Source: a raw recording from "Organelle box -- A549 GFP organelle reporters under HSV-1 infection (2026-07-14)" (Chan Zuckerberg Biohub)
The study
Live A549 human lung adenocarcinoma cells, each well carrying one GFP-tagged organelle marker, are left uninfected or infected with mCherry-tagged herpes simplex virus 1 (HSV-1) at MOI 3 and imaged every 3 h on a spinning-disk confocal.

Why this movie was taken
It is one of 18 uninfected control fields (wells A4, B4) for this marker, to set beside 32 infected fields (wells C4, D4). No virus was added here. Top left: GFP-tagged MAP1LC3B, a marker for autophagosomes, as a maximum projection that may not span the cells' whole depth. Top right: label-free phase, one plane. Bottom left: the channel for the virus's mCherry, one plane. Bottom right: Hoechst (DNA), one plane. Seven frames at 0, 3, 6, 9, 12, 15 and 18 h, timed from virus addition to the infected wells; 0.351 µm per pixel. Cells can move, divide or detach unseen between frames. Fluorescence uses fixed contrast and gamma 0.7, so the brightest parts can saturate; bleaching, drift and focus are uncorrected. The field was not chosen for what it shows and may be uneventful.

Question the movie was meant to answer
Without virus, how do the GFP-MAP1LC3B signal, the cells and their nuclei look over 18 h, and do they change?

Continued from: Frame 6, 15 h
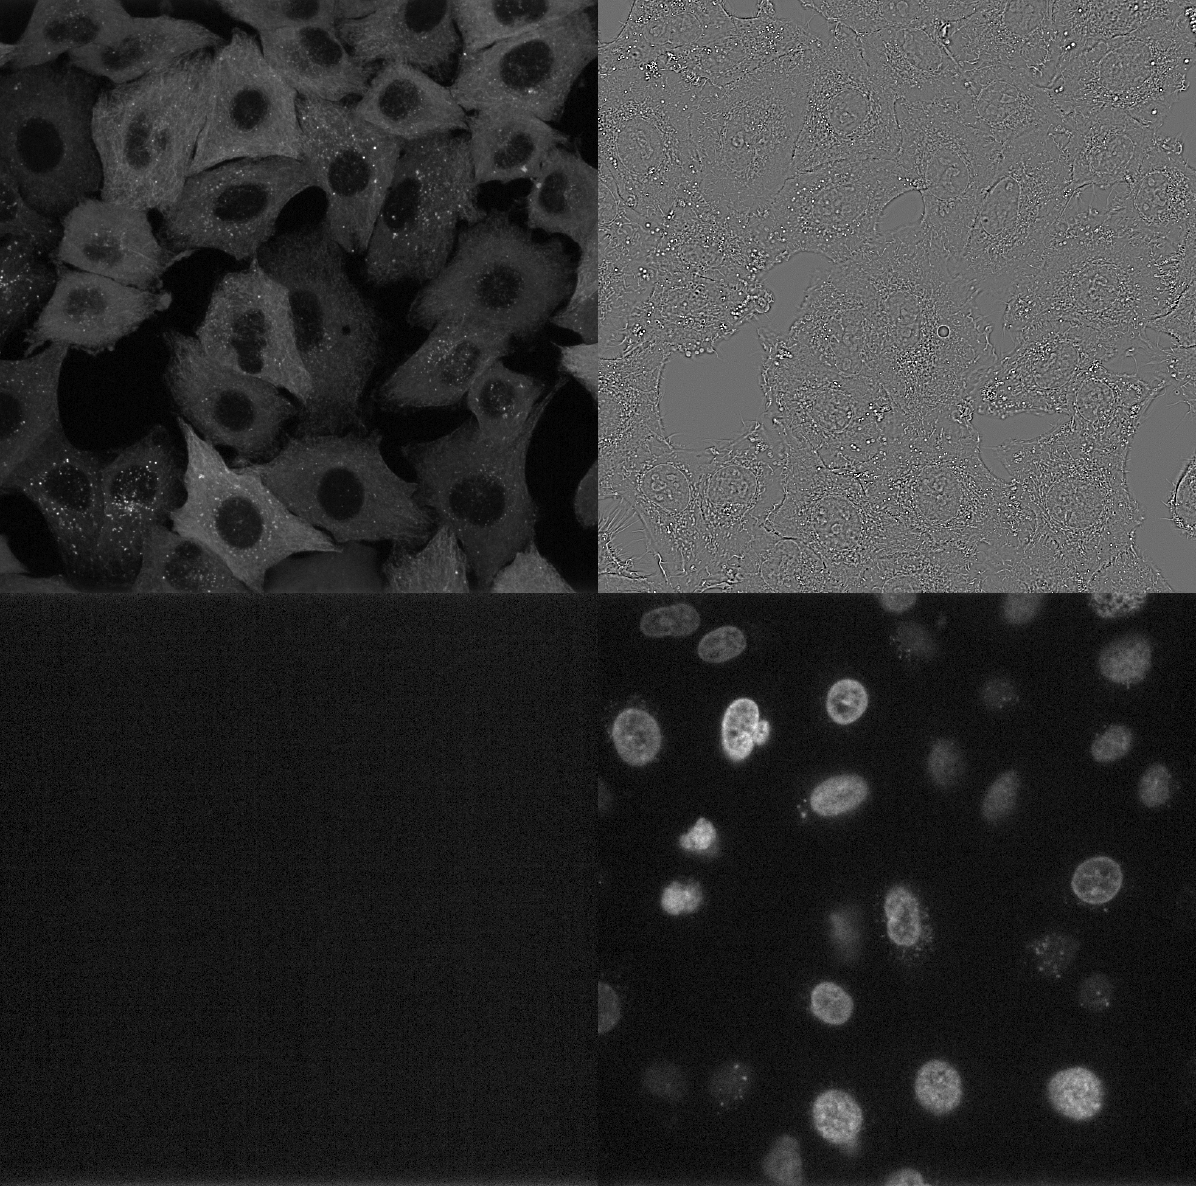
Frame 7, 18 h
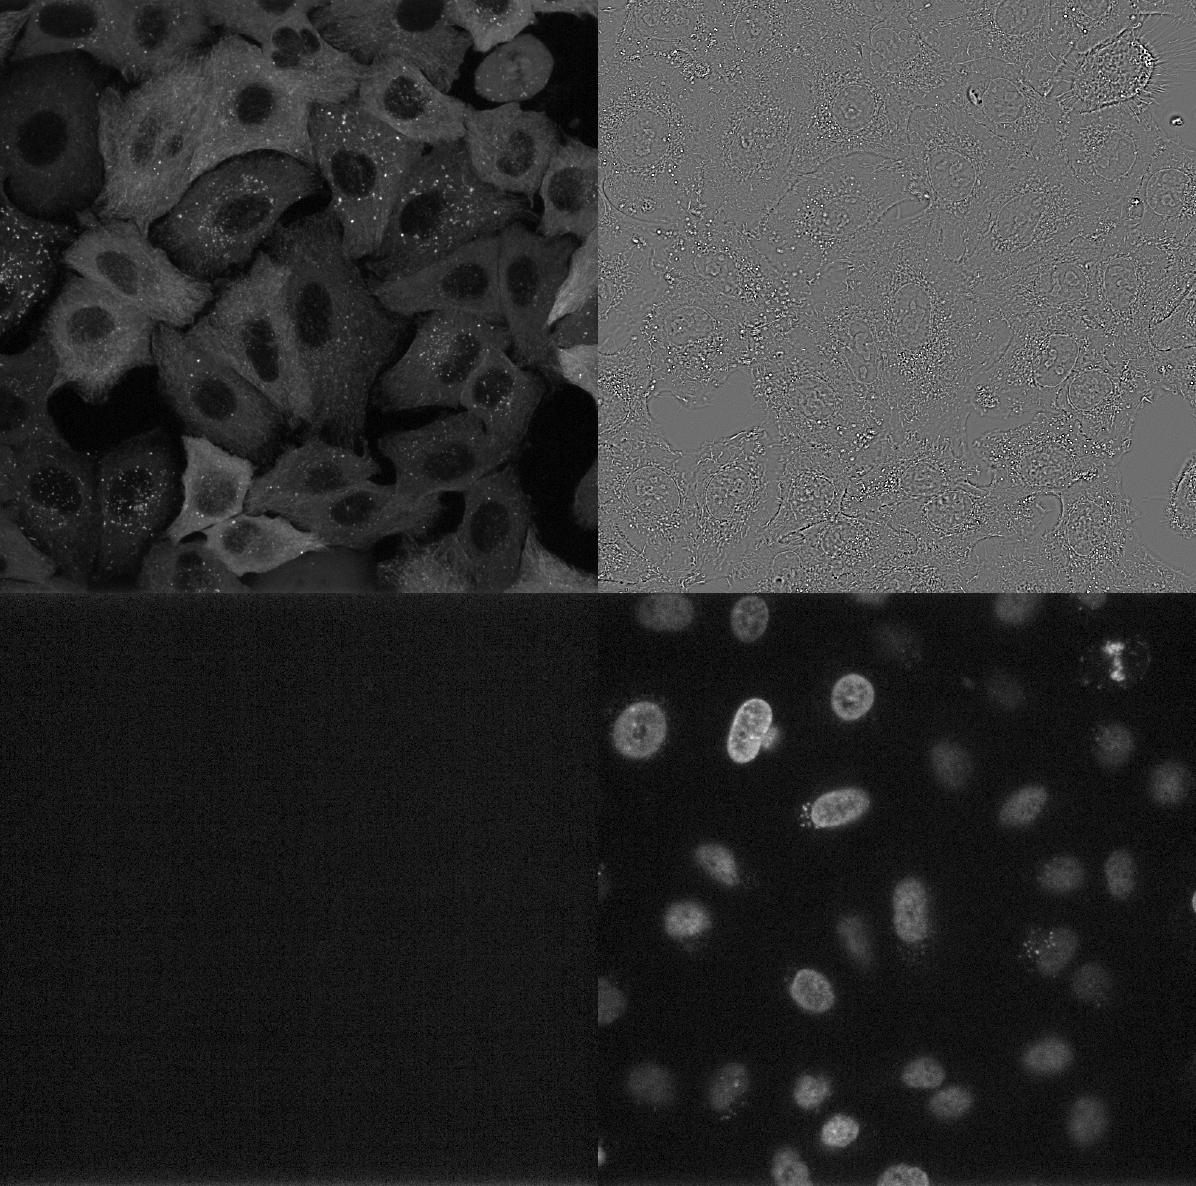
The uninfected cells keep proliferating: four lower and right-hand interphase cells have each been replaced by two smaller neighbours with small nuclei, so they probably divided between frames. At the upper right, another cell has rounded up on retraction fibres. Its Hoechst signal is a compact bar with uneven ends and GFP-MAP1LC3B no longer leaves a nuclear void, consistent with a near-metaphase plate seen edge-on. The left-hand pair's nuclei are smoother with clear GFP voids, supporting nuclear re-formation after mitosis. One presumed daughter of the cell in mitosis at 12 h now has a nuclear void split into about three rounded lobes; uneven nuclear reassembly could explain this, though its Hoechst signal is too defocused to confirm it.

The lower-right mothers and their daughters alike carry few bright puncta. The lower-left daughters' puncta have dimmed, while the central, formerly blebbed cell gained puncta around its nucleus and the presumed first daughters have regained bright ones, again suggesting local shifts between formation and clearance.

The side body in the upper-left spread pair persists beside its own GFP void, favouring a nuclear bud or micronucleus over a turned lobe. Over 18 h, cell cover rises from about 40% to 72% of this virus-free field. Bright puncta become sparser per cell area, mostly by 9 h, while puncta per nucleus show no steady trend, and no cell gains mCherry.

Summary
Unconjugated GFP-MAP1LC3B is spread through the cytoplasm; its lipid-linked form gathers on autophagosomes as puncta, which lysosomes clear. Puncta therefore report a balance, not flux. At 0 h the subconfluent cells showed a diffuse pool with scattered puncta, and a few were compact or blebbed. Those spread by 3–6 h, so their rounding was reversible. Spreading and division then filled much of the open space, raising cell cover from about 40% to 72%. One cell had probably divided by 3 h. Another rounded up in prometaphase at 6 h and had become two spread daughters by 9 h, when a second pair had also appeared at the upper left; two more were in mitosis at 12 h, four divisions had finished by 15 h, when an edge nucleus looked prophase-like, and four further cells were replaced by pairs by 18 h, when another sat near metaphase. Nuclei rose from about two dozen to the upper thirties, though migration and focus may contribute. Puncta shifted cell by cell: the presumed first daughters brightened at 6 h, dimmed by 9 h and brightened again by 18 h, while the lower-left daughters stayed punctate from 9 to 15 h and then dimmed.

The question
Partly answered. Without virus, the cells stay attached, spread and multiply, apart from a condensed dead nucleus that faded between 0 and 9 h. Their nuclei remain mostly smooth and oval except those dividing or lobed. GFP-MAP1LC3B keeps a diffuse pool excluded from interphase nuclei, with puncta that vary between cells and over hours. Across the field, bright puncta thinned from about 25 to 8 per 1,000 µm² of cell by 9 h and stayed near 8–11 after that; three other control fields also thinned by 9 h. Puncta per nucleus showed no steady trend, so spreading, thinning and bleaching may explain much of the fall. Loss of the nuclear void accompanied mitosis (6, 12 and 18 h). The mCherry channel showed only faint debris-associated smudges (3 h, and fainter from 12 to 18 h), whereas in one infected field its signal climbed strongly after 6 h. Flux cannot be inferred, uncorrected bleaching hides small intensity changes, and four control fields from two wells still give only a rough range.

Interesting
1. In the left cell of the upper-left spread pair, the nucleus was roughly oval at 0 h, had a small side lobe at 3 h and a side body with its own GFP void by 6 h, which persisted to 18 h. No division was seen, so it may be an interphase nuclear bud; rotation or a missed division could also explain it. A presumed daughter of a 12 h mitosis also had a multilobed void at 18 h. Moderate confidence for the first, low for the second. Test with faster 3D imaging of lamin and histone markers.

2. The lower-left sisters shared a high puncta load while the upper-left pair, of similar age, had few at 9 and 12 h. Each pair resembled its mother in interphase (about 43 bright puncta at 3 h against 12 at 6 h). Daughters may inherit an autophagic or lysosomal state. Low confidence, given few pairs. Test by tracking many lineages with tandem mCherry-GFP-LC3 and bafilomycin A1.

3. Divisions clustered after 12 h, and several mothers had large nuclei at 15 h. This could be partial synchrony after plating, or chance. Low confidence. Test with FUCCI reporters across all control fields, varying plating time.

